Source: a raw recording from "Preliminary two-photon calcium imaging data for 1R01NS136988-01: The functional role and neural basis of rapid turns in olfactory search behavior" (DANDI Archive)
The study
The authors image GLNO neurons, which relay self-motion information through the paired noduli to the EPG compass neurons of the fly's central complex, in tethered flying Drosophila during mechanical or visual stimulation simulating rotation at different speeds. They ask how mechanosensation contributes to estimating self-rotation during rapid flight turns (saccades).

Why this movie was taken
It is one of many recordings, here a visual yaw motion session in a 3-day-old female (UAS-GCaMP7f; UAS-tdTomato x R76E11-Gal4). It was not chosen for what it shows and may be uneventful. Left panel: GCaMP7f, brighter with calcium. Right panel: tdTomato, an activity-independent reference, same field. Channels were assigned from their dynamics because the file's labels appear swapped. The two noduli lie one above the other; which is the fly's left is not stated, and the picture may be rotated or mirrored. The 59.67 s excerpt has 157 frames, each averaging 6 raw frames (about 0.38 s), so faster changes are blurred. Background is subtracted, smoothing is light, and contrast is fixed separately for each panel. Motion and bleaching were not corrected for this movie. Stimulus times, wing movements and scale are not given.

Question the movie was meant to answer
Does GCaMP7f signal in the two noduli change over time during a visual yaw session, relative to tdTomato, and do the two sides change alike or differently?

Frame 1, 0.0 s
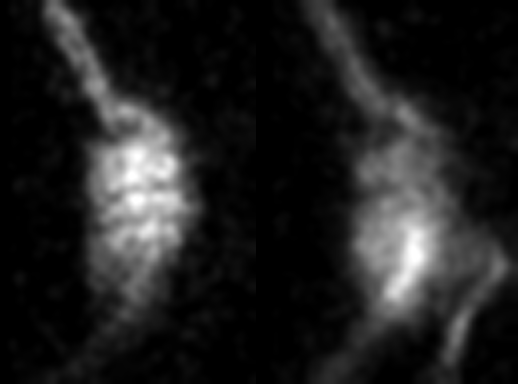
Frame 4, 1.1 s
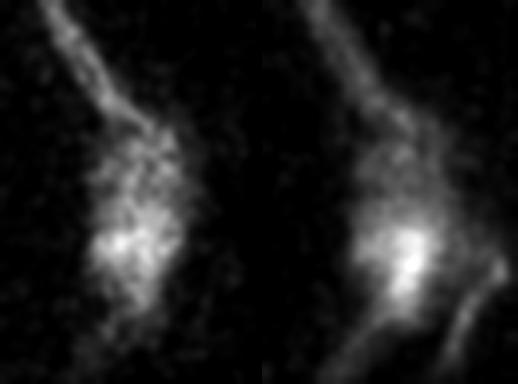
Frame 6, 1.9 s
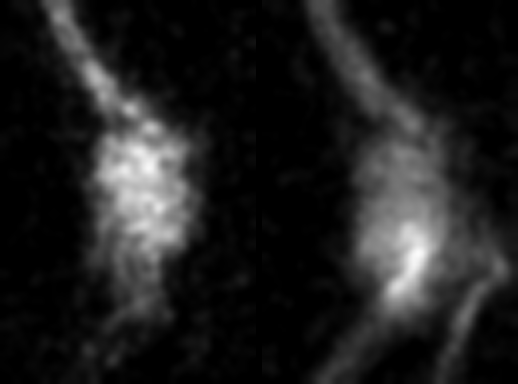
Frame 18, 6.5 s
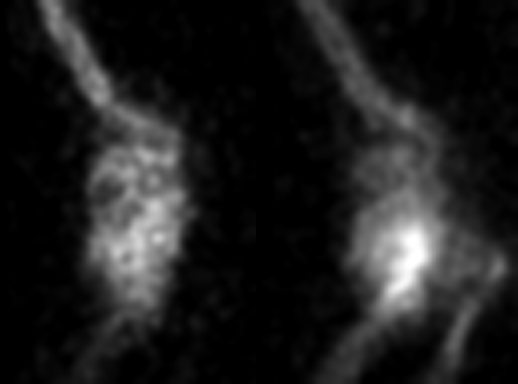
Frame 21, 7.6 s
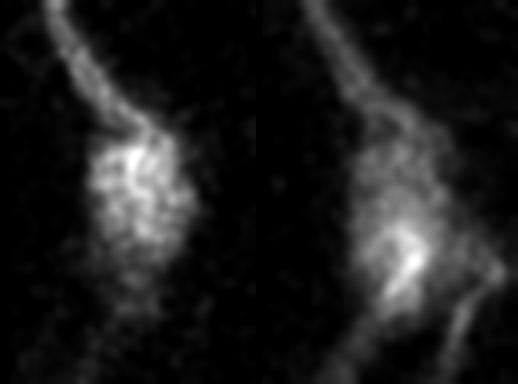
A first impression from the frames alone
Lower-side leads recur about every 5 to 8 s, a loose rhythm the notes dismissed. The notes found no rhythm because they counted every partial lower-side rise. Counting only the balance reversals, and merging 11.9 to 12.6 s with 13.8 to 14.5 s, gives centres near 1, 6.5, 13, 19.5, 26, 32, 39.4, 45, 51 and 56 s. The spacings are therefore about 5 to 8 s, mostly 5.5 to 6.7 s. Two brief extra leads (41.3 and 54.0 s) do not fit, and the timing drifts by over 1 s from a strict clock. Inference: this could be a jittered visual stimulus cycle, spontaneous turn attempts with a minimum interval, or a slow intrinsic switch between the two inputs. The merging and exclusion were done after the fact, so chance is a serious alternative.

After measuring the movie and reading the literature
No firm six-second rhythm; perhaps a 12.5-second cycle
The left-right switching of turn-sensing input neurons in this fly shows no reliable 6-second rhythm; three other visual-motion recordings clearly repeat every 12.5 seconds, probably following the moving display, and this recording shows the same cycle only weakly.

GLNO neurons carry self-rotation signals into the paired noduli, so the two sides should trade places as the scene, or the fly, turns one way and then the other. That trading is plain here: upper and lower GCaMP7f are anticorrelated and tdTomato varies far less. The whole-panel red image shift does correlate with the balance (r=-0.53), but registration leaves the trace unchanged (r=0.999).

All ten leads listed by the first reader are present. Their regularity is not secure. Without merging, intervals scatter widely (CV 0.38-0.68 against 0.12), and the autocorrelation near 6 s is 0.10, within red noise (p=0.26-0.39). A post hoc merge leaves spacing more even than surrogates (p=0.017). By the reader's own refuting test, a 6 s rhythm is not supported.

The other movies show what may lie behind it. Three of three other visual-yaw sessions, from three flies including this one, repeat every 12.2-12.6 s, which survives a scan over periods (p<=0.0013), and each is predicted by other flies' sessions on a shared session clock (p<=0.0033). Of two mechanosensory sessions, neither passes the scan, but one, also filed under visual motion, partly follows the visual profile (p=0.064 overall; 0.013 after 12.5 s), so the contrast is clean in one of two.

For the main movie the evidence is mixed. For: a 12.5 s fit at periods taken from the other sessions (p=0.017-0.024), and prediction by the same fly's other session (r=0.30, p=0.006; p=0.013 without the first 12.5 s). Against: no significant period on a scan (p=0.33), no prediction from other flies (p=0.18), and lower leads at the two expected phases in 4 of 5 cycles each, which surrogates reach often (p=0.18 and 0.19; all). So a weak shared cycle is likely, and two leads per cycle could mimic 6 s, but most variance is unexplained.

That the cycle is a visual trial is inference: the stimulus log, wing data and a dark control are unavailable. Six-frame averaging (0.38 s) cannot create a period of many seconds, though it blurs brief leads. Excerpting matters: all four visual excerpts begin at cycle phase 3.6-3.9 s, so window choice was probably response-linked; this can align the first cycle, but not repeat it, and the tests without the first 12.5 s hold for the three other sessions. With only 60 s, about five cycles, power is low.

No source paper exists. The nearest opened result is P-EN flip-flop between noduli during walking turns; yaw tuning of nodulus neurons is known in locusts. What remains is an ordinary GLNO example, of low interest.

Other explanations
1. Chance plus after-the-fact merging, no rhythm beyond red noise. For: no 6 s autocorrelation peak (p=0.26-0.39), interval CV 0.38-0.68 unmerged, no significant period on an 8-20 s scan (p=0.33). Against: same-fly cross-session prediction (p=0.006), merged CV p=0.017. About 30% as a full account of the timing; about 85% as the verdict on a 6 s clock.
2. Spontaneous turn attempts. For: most variance is off-cycle; extra leads at 41.3 and 54 s. Against: the part shared between the two sessions of this fly. Untestable without wing data. About 15% as main cause, likely contributor.
3. Intrinsic slow switch between sides. For: off-cycle variance. Against: shared phase between sessions. About 5%.
4. Motion, bleed-through or display. For: red-panel shift r=-0.53, tdTomato ratio r=0.91 with the balance. Against: registration leaves r=0.999; removing shift by regression raises the same-fly prediction to r=0.44. The red change is most simply bleed-through (inference). Under 3%.

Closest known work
Nearest opened: PMC5440168 (passages): P-EN calcium flip-flops between the noduli with turn direction in flies walking in darkness. Same: opposed nodulus signals linked to rotation. Differs: P-EN not GLNO, walking, no repeating visual cycle.
PMC9477501 (passages opened): GLNO supplies PEN neurons; cites fly LNO imaging and bee recordings as consistent with optic-flow self-motion input. Anatomy only.
PMC10175609 (passages opened): locust CL2 neurons innervating the noduli are tuned to simulated yaw direction. Differs: species, cell type, single-cell recording.
Not opened: PMC10354172, PMC6283239.
Left as new: only a GLNO example in tethered flight with a 12.5 s cycle, which the experiment itself probably imposed.

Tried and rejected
6 s autocorrelation: not significant here, while the same method finds 12.5 s in 3 of 3 other visual sessions. Threshold sweep for a stable interval: none. Half-cycle clustering: Rayleigh p=0.0006 for the ten selected leads, 0.026 with the two excluded ones, 0.035 for 14 thresholded events, 0.17 for all 17 peaks. Prediction from all other visual sessions: p=0.066; after 12.5 s, p=0.094; from other flies only, p=0.18. Fixed-period significance in this movie does not survive a period scan (p=0.33). Motion as cause rejected. One script failed on formatting, rerun as a check. My first draft said the late lead was 5 of 5 and gave 85% for this movie; a check lowered both.

